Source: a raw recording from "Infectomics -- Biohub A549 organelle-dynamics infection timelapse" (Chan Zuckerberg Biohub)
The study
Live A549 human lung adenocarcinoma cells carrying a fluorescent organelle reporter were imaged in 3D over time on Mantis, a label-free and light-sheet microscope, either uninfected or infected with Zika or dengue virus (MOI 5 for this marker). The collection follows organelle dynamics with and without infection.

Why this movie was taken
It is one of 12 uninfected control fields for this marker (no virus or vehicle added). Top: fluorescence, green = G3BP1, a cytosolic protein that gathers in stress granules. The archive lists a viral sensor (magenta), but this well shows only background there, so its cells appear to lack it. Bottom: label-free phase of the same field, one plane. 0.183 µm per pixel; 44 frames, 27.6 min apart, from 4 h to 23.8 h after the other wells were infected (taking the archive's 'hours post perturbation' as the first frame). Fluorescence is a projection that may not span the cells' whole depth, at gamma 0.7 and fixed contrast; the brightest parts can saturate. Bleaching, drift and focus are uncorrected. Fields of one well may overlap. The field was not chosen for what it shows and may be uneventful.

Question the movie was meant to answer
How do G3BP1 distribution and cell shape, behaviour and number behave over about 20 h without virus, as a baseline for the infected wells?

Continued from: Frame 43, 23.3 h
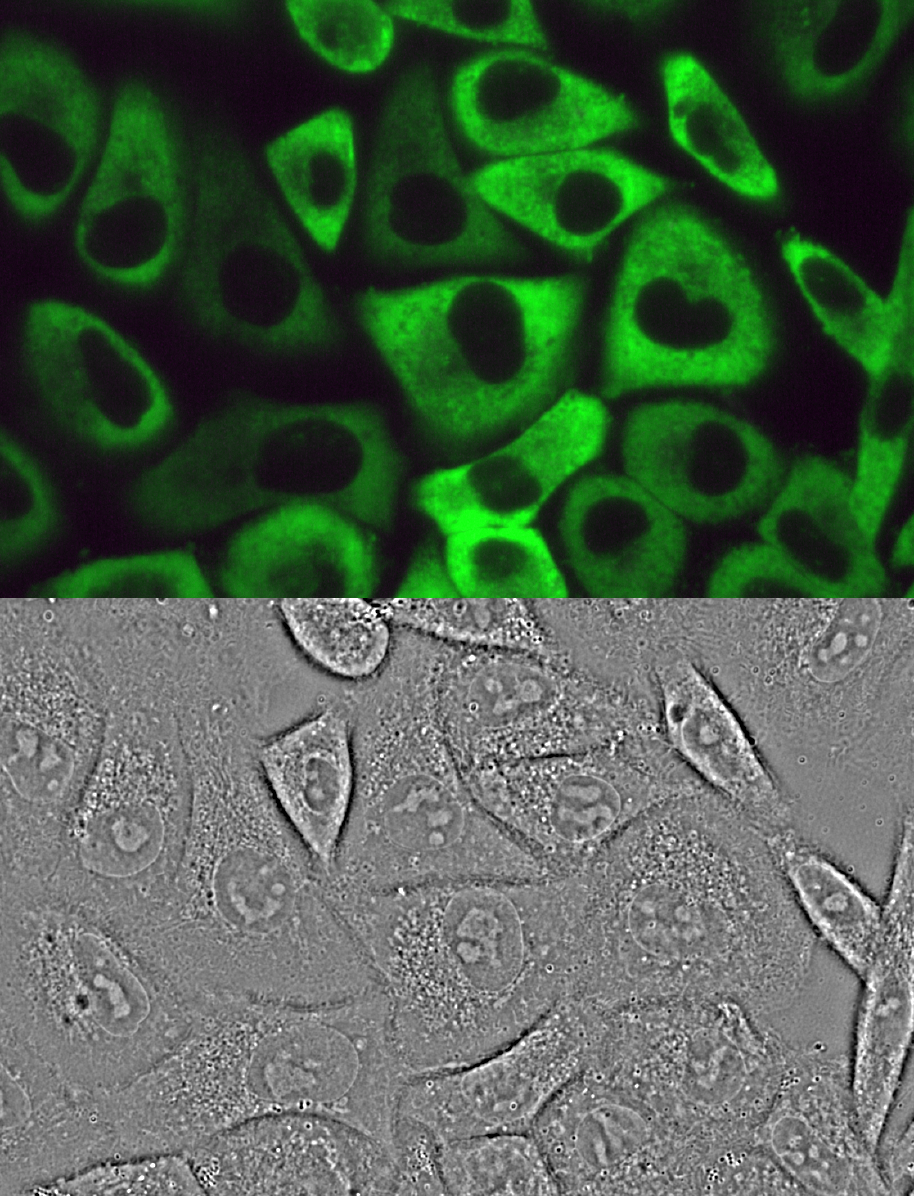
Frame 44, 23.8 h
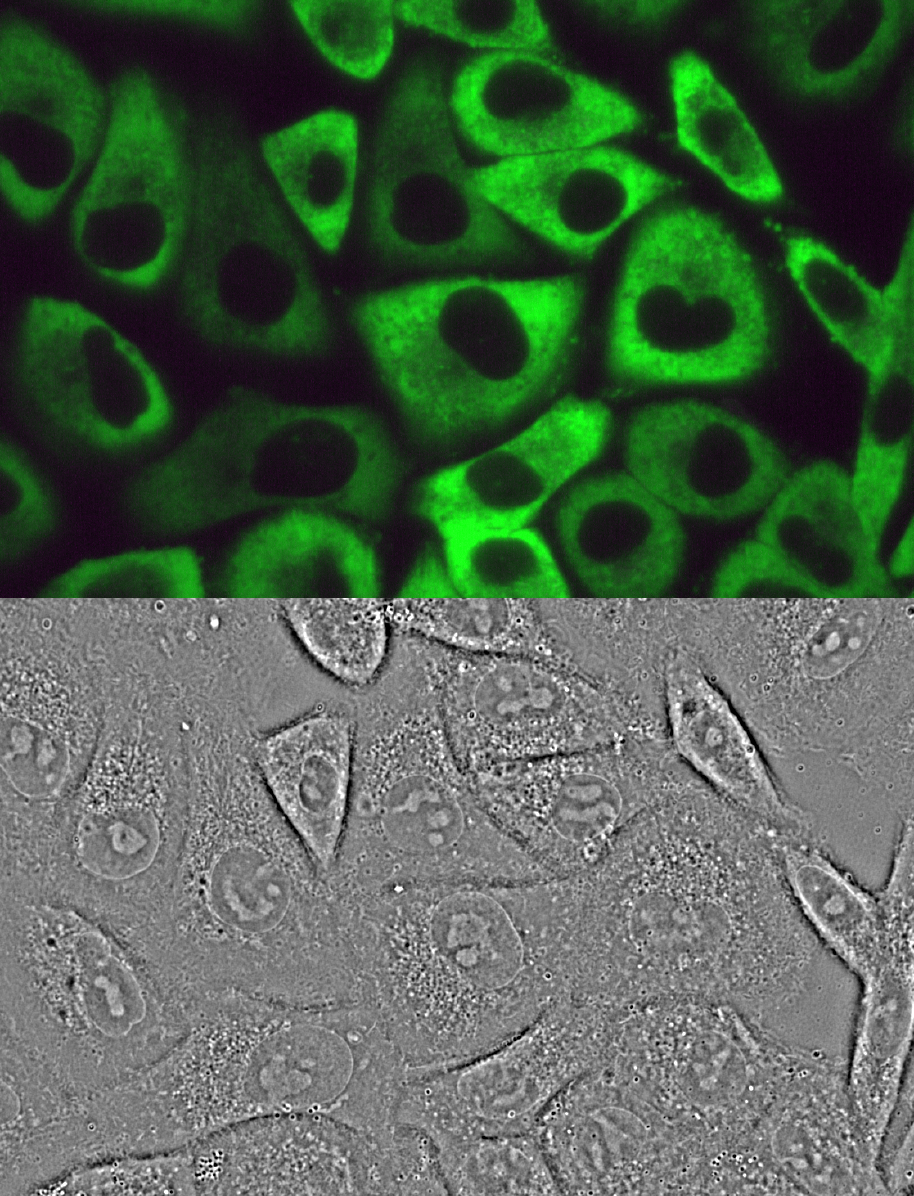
The culture ends as it began, with G3BP1 dispersed in the cytoplasm and kept out of interphase nuclei. Over this last interval the cells make only small adjustments. The sister of the vacuole-bearing daughter smooths its rough tip and draws it back slightly, leaving G3BP1-containing specks in the gap, probably membrane remnants or retraction fibres. The large central cell's oval nucleus tilts further, while the notched nucleus now faces the cell's narrow end almost squarely. A patch of lower G3BP1 lies just beyond its notch, probably where clustered organelles such as the Golgi displace cytosol, though no marker tests this.

As a baseline, about 20 h without virus brought nine clear divisions, one probable one and no visible death. Rounding, blebbing and mitosis redistributed G3BP1 reversibly without general stress-granule formation, and isolated perinuclear foci never spread. No stressor was applied here, so these cells' capacity to form granules remains untested.

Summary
These uninfected cells maintain dispersed, cytoplasmic G3BP1 while migrating, changing shape and dividing. At 4.0 h, interphase nuclei exclude G3BP1; a blebbing cell regains a smoother cortex by 4.9 h, so its blebbing did not signal death, and it elongates through its blebby pole until about 6.8 h. The first division separates daughters by 8.1 h and a second, in a large flat cell at the upper right, by 10.0 h. Five more cells divide between 11.4 and 13.7 h, followed by the formerly blebbing cell at 15.5 h and a bright cell at 18.3 h. A tenth division, after rounding at 20.6 h, is probable.

Each mitosis redistributes G3BP1 in the same way: the protein enters the former nuclear space, probably through envelope breakdown, and chromosome-rich patches often stay dark. Daughters soon regain nuclear voids as their envelopes reform. Rounded cells sometimes look dimmer, and thick cells' nuclear voids blur and sharpen, probably because of mixing and limited imaging depth rather than protein loss. By 23.8 h, most cells are spread again with clear nucleoli and nuclear voids. A few perinuclear foci come and go without becoming a general stress response.

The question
Partly answered. G3BP1 distribution and cell behaviour are clear: cytoplasmic G3BP1 at 4.0, 10.4 and 23.8 h, with mitotic mixing at 9.5, 14.6 and 18.3 h and recovery afterward. Cells migrate, bleb, retract and respread reversibly. Nine clear divisions and no visible death show a proliferating culture, and the visible population rises modestly, from the low to the high twenties by rough count including partial cells.

Cells crossing the borders prevent a true growth rate. Tiny foci are unidentified, and limited depth could hide others. One unstressed field cannot establish well-to-well variation, granule-forming capacity or any viral effect.

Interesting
1. *Respreading differs between sister pairs.* The dim pair spread by 11.8 h. The bright pair, born by 11.4 h, stayed round for about three hours; one sister then elongated, while the other stayed compact and rounded and blebbed again at 18.3–19.2 h. Both are still thick and refractile at 23.8 h. Inherited adhesion, retained retraction fibres or crowding could explain this. The difference is clear; the cause is a guess. Track many pairs with paxillin and actin markers on micropatterns.

2. *A large vacuole goes to one daughter.* It swells from about 3 µm at 4.0 h to nearly 7 µm by 10.4 h, persists in the rounded mother at 14.6 h, enters one daughter by 15.5 h and has shrunk to about 3 µm by the end. Asymmetric inheritance is nearly certain here, but could be chance for a single organelle. Dextran loading and LAMP1 imaging would identify it; following sisters would test whether cycle length or survival differs.

3. *A notched nucleus turns with a persistent perinuclear organization.* Its notch held a G3BP1 focus early, turned by roughly 75° between 19.7 and 21.0 h and faces clustered vesicles at 23.8 h. This suggests a centrosome or Golgi region indenting the nucleus, with moderate confidence. Centrosome, Golgi and lamin markers, plus dynein inhibition, would test it; TIA1 or poly(A) RNA would test whether the focus is a granule.

